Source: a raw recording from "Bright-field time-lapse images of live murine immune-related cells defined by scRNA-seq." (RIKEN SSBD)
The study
The depositors filmed single live mouse cells in bright field, then isolated each with an automated cell picker and profiled it by single-cell RNA sequencing, which gave its type. One set covers three cell lines (T cell, leukemia, hematopoietic progenitor); another covers primary CD4+ T, CD8+ T and B cells.

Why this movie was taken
It is one of many single-cell recordings in a collection pairing label-free images with sequencing-defined types; it was not chosen for any event. It shows one cell assigned to the T cell line, imaged in a mixture of the three lines (inferred from the file name). No treatment, stimulus or control is recorded; medium, temperature and substrate are unknown. Nikon Ti2-E, 20x objective, one focal plane, greyscale; brightness is optical contrast and depends on focus, not a reporter. 30 frames, 1 min apart, 0 to 29 min. Field 32 x 32 µm, enlarged 4x to 0.08 µm per pixel, fixed contrast, no frames dropped or averaged. The crop appears re-centred on the cell (inferred), so travel across the dish cannot be read.

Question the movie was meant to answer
What do the outline, size and internal texture of a cell of this type look like in bright field, and do they change over 29 minutes?

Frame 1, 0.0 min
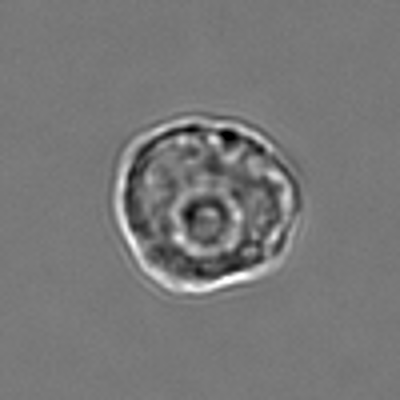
This is a single mouse cell, assigned by sequencing to a T cell line, alive and filmed without label. Proliferating T-lineage cells typically have a large nucleus with prominent nucleoli and a thin shell of cytoplasm holding mitochondria, vesicles and lipid droplets. Beneath the membrane, an actomyosin cortex keeps the cell round under tension, and local actin growth or cortical weakening lets it ruffle, bleb or polarise. With no stimulus recorded, the movie probes only how much this architecture rearranges by itself over 29 minutes.

The cell is now about 14 µm across, well above the 6–8 µm usual for resting mouse T cells and consistent with a growing, cycling line cell. Its continuous, sharp boundary suggests an intact membrane. The cortex is not uniformly rounded: one flank pushes out into a blunt corner with a doubled edge, probably a shallow ruffle or bleb, but no uropod or long protrusion is visible. Small, high-contrast bodies lie mostly near the periphery, probably vesicles or droplets. Off centre sits a ringed body nearly 6 µm across; it could be a large nucleolus or a vacuole, with defocus adding to the rings. The nuclear envelope cannot be traced confidently, and I see no cleavage furrow or metaphase plate.

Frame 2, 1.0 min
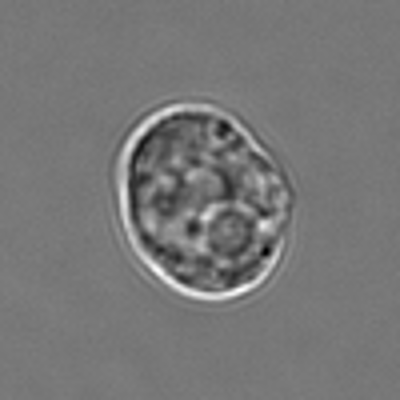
The cell remodels its cortex within a minute, changing from a roughly round outline to a blunt oval about 16 by 12–13 µm. The doubled edge beside the corner has smoothed into a convex curve, which fits a shallow ruffle or bleb being drawn back in. The corner itself persists as a blunt angle with an indistinct, broken boundary, and the flank on its other side has flattened. Actomyosin turns over in tens of seconds in other leukocytes, so local contraction and relaxation could do this without a stimulus. I see no true protrusion or uropod.

The interior rearranges too. The ringed body sits about 2.5 µm closer to the smoothed flank, with a fainter rim, and a second rounded outline is now visible beside it. Such a displacement slightly favours a vacuole over a nucleolus, but a loosely attached cell tilting through the focal plane could produce the same change. Simple in-plane rotation fits poorly, because a dark body under the opposite edge has barely moved.

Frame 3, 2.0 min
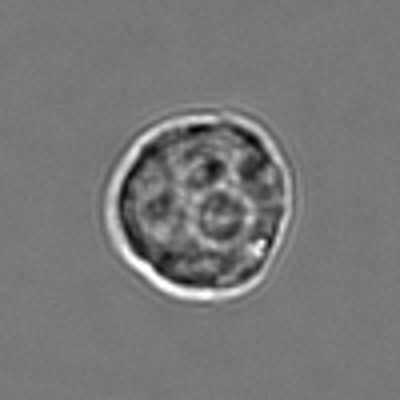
The cell rounds up again, going from the blunt oval to a nearly circular outline about 14–15 µm across with little change in projected area. That fits a cortex redistributing tension around a roughly constant volume better than swelling or shrinkage, though tilting of an elongated cell could also shorten its long axis. The flattened flank now bows outward, and the boundary that was indistinct beside it is continuous, so the blur was probably local relief or focus rather than a membrane breach. A slight kink on the opposite flank suggests the cortex is still uneven.

The ringed body moves about 1.5 µm back toward the centre, keeps its size and regains a complete rim. Its interior now shows texture, which weakens my earlier lean toward a clear vacuole. With other dark bodies nearby, it could be one of several nucleoli, but I cannot trace an enclosing nuclear envelope. A peripheral granule beside it is now strongly refractile, probably from a shift in focal depth.

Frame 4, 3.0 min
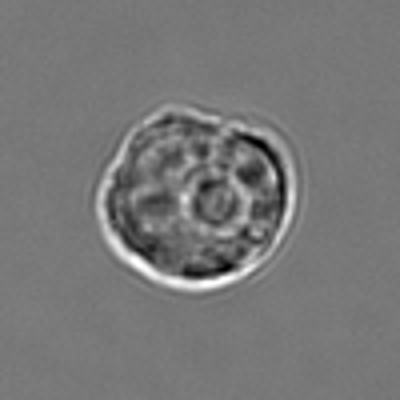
The cell breaks its round symmetry again. One stretch of cortex pushes out roughly 1 µm into a blunt corner, while the membrane flattens or dips slightly on both sides of it, with a small notch separating the corner from the next smooth lobe. The angular shape fits an actin-driven ruffle, or contraction of the neighbouring cortex, better than a smooth hemispherical bleb, though one focal plane cannot settle this. As similar relief came and went in the first two minutes, the cortex seems to be repeatedly active, and this is still not a uropod or a stable front.

The interior is steadier than the edge. The ringed body shifts less than 1 µm relative to the cell and keeps its size and textured centre, and the dark body beside it stays near the same flank. This favours local cortical remodelling over a large whole-cell tilt, but does not separate nucleolus from vacuole. The peripheral granule loses its strong refractility, consistent with passing through focus.

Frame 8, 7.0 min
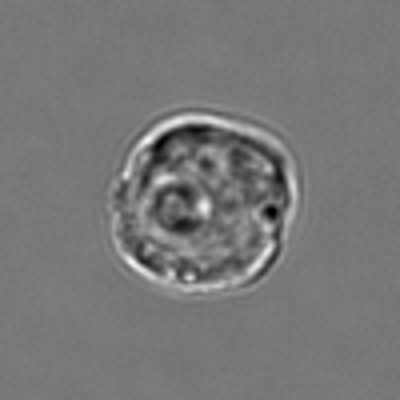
The cell keeps shifting cortical activity from one flank to another without settling on a front. The corner seen at 3 min smooths away by 5 min. A pale, broad lobe then swells on another flank, about a quarter-turn away, at 6 min and has mostly shrunk by 7 min, leaving an irregular edge. Its smoothness and sparse contents suggest a bleb, where pressure pushes membrane out before actomyosin rebuilds beneath it; blebs in other cells retract over 1–2 min (PMC4632591). A new notch and doubled edge lie on the far side, but I see no aligned chromosomes to suggest a cleavage furrow. The cell remains about 13–16 µm across.

The interior was not lastingly steadier than the edge, as my last note implied: the ringed body travels nearly 4 µm across the middle while staying round. A dark granule meanwhile settles against the opposite cortex, and a small ringed vesicle moves to a third flank. These differing paths suggest rolling, internal flow or both, and still allow nucleolus or vacuole.

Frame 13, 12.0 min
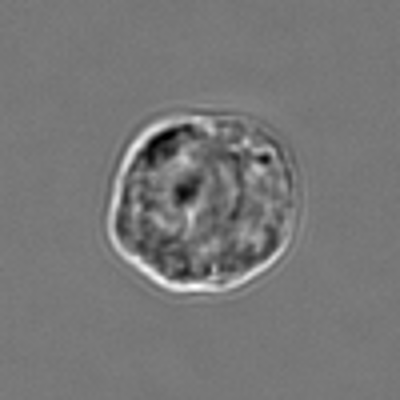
The cell keeps remodelling its cortex without polarising. The notch and doubled edge of 7 min are gone by 9 min, which argues against a furrow. One side then tapers bluntly at 10 min, the outline turns angular at 11 min, and by 12 min the cell is rounder, 14–15 µm across, with shallow lobes. Tension is probably still being redistributed by actomyosin turnover, and no stable front or uropod has formed.

The ringed body, sharply rimmed and about 5 µm wide through 11 min, loses its closed ring by 12 min, and a compact dark spot lies 2–3 µm away. Rolling out of focus is the likeliest cause, because a granule near another flank also vanishes in that minute and a dark patch appears under the cortex. If it is a vacuole, collapse or fusion is possible; a nucleolus would rarely dissolve so fast. A persistent dark granule, probably the same one, shifts about 4 µm along its flank, unlike the wandering ring, so rigid in-plane rotation alone cannot explain the motion.

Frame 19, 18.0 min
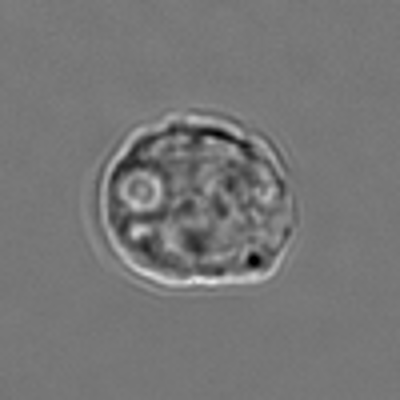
The cell keeps turning over its cortex without committing to a front. It is oval at 14 min, fairly smooth at 15 min and blunt-sided at 16 min, then pushes out two shallow, pale lobes at 17 min, probably small blebs. By 18 min both are gone, and a stepped, doubled edge has formed on another flank while the side opposite it flattens. At about 15 by 13 µm, the cell shows no clear swelling, shrinkage or division.

The ringed body is back at 13 and 14 min, about 4.5 µm wide near the same flank, which argues that its loss at 12 min was a passing change of focus rather than collapse or dissolution. It fades to a vague patch at 15–16 min. A granular round body shows within about 2 µm of that place at 17 min and is sharply ringed by 18 min, with its contrast reversed: a bright ring in a dark surround replaces the dark interior in a bright rim. Transparent objects nearly vanish at exact focus and change sign across it (PMC3928359), so one durable body, probably a vacuole beside the cortex, may have crossed the focal plane; a second body rolling in is not excluded. The compact dark spot of 12 min probably persists to 17 min, drifting about 3 µm inside a smoother central zone with partial borders from 15 min, which would fit a nucleolus in a nucleus.

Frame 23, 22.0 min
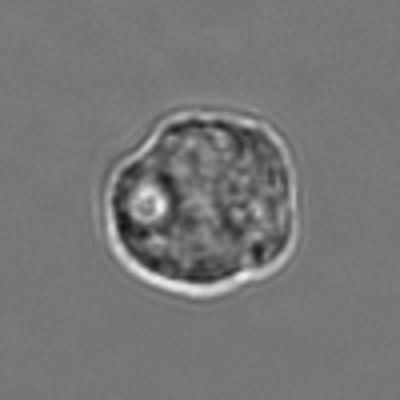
The cell keeps remodelling its cortex while its interior holds together, suggesting less rolling than before. Its outline tapers bluntly at 19 and 21 min, with an irregular flank at 20 min. By 22 min it is about 15 µm across, with a broad hollow near the ringed body and a small notch roughly opposite. Together these might suggest a furrow, but they are shallow and unequal, and no chromosome plate is visible, so local actomyosin contraction is likelier.

The ringed body stays beside the same cortex, shifting only 1–2 µm and remaining about 3–3.5 µm wide. A small refractile granule lies about 3 µm from it, faint at 21 min. That persistence favours a stable vacuole or large endosome with an attached or neighbouring granule; its changing centre could reflect moving contents or focus. The dark granule also keeps to its flank. An oval body about 3 µm wide becomes distinct centrally at 19–21 min, then fades. Its place within a paler, partly bordered zone fits a nucleolus; straight streaks nearby at 21 min could be nuclear folds. Its fading is probably a focus change, since a nucleolus would rarely disassemble within a minute.

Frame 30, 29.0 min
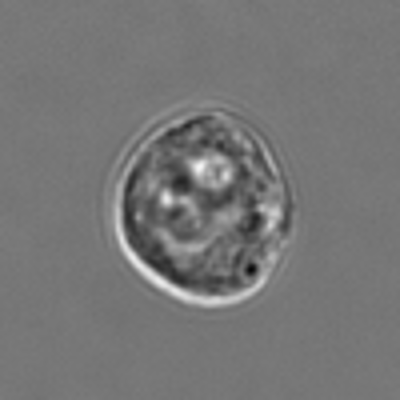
The cell reaches the end of the movie still shifting cortical activity without polarising or dividing. The hollow and notch of 22 min are gone by 26 min, which argues against a furrow. A blunt corner with a doubled edge juts from one flank at 25 min and has rounded off by 26 min. A pale, doubled rim then lifts on one flank at 27 min, and a dark-edged lobe on another at 28 min. By 29 min that side has a doubled, indistinct edge, and the cell is about 15 by 13 µm. This fits brief blebs or ruffles, possibly one travelling around the cortex, but blebs in other cells retract over 1–2 min (PMC4632591), so one-minute sampling cannot show that.

The oval body that faded at 22 min is faintly visible again at 23–24 min, which supports a focus change. The ringed body then moves about 4 µm, from the cortex to the middle, between 24 and 25 min, so my suggestion of less rolling held only briefly. Its refractile granule stays 3–4.5 µm away while the axis joining them swings about 90° one way from 24 to 27 min, about 45° back at 28 min, then forward again at 29 min. The dark granule near the edge turns in the same sense in the last two steps, though its roughly 7.5 µm jump at 29 min may mix two granules. This shared motion suggests rolling and favours a durable vacuole or endosome with a linked granule. A curved border around a rounded body at 29 min could be nuclear envelope and nucleolus.

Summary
This T-lineage line cell keeps its projected size roughly steady and stays unpolarised while its surface and contents keep rearranging. Actomyosin beneath the membrane probably holds it near round, with local weakening or contraction raising brief ruffles and blebs. The cell goes from round to blunt oval at 1 min and rounds up again at 2 min. A corner forms at 3 min and a broad, bleb-like lobe at 6 min, which has mostly shrunk by 7 min. Shallow lobes or doubled edges follow at 17–18 and 25–29 min. Notches at 7 and 22 min disappear, so neither became a cleavage furrow.

Inside, a ringed body about 4.5–5 µm wide wanders, loses its ring at 12 min, regains it at 13–14 min and fades at 15–16 min. From 17 min a round body appears at nearly the same place, bright-ringed by 18 min, and lasts to the end. It may be the same body seen from the other side of focus. Rolling, internal flow and focus changes probably all contribute. The cell shows no division, lysis, stable front or uropod.

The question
The movie answers partly. The outline is clear: this cell is rounded but uneven, about 13–16 µm across, with a continuous edge in most frames. It changes minute by minute, while projected area stays near 160 µm², varying by a few percent with no sustained trend. The kymograph agrees: the sampled edge mostly stays within about 1 µm of its starting position, apart from a larger swing at 20–21 min that may include re-centring. Texture is granular, with ringed bodies and peripheral granules, and it changes throughout. What these bodies are, and how much is real rearrangement, stays unresolved in one focal plane. One cell cannot define its type: of three other cells assigned to this line, all change outline, but only one carries a similar bright ringed body, visible throughout its recording.

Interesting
1. Cortical activity moves between flanks without settling (3, 6–7, 17–18, 25–29 min). The cell may be mechanically excitable but unpolarised, or stressed by handling. I am fairly sure of the shape changes, unsure of the cause. Blebs in other cells retract over 1–2 min (PMC4632591), so one frame per minute undersamples them. Faster imaging with an F-actin and myosin reporter, plus blebbistatin and a viability dye, would test this.

2. The bright-ringed body persists from 18 to 29 min with a refractile granule 3–4.5 µm away. The two swing together through about 90° from 24 to 27 min and partly back at 28 min. It could be a vacuole or large endosome with a linked droplet or lysosome, carried by a rolling cell. Confidence is moderate for persistence and shared motion, low for identity. Fluid-phase dextran, LysoTracker and a neutral-lipid dye would distinguish these.

3. The early and late ringed bodies may be one object. The early one has a dark interior in a bright rim; the late one is a bright ring whose dark surround lies about where that rim was, and between them only a vague patch shows. Transparent objects nearly vanish at focus and change sign across it (PMC3928359), so a durable body could have crossed the focal plane at 15–17 min. Confidence is moderate; two bodies exchanging places would look similar. A z-stack each minute, with a DNA dye to exclude a nucleolus, would settle it.

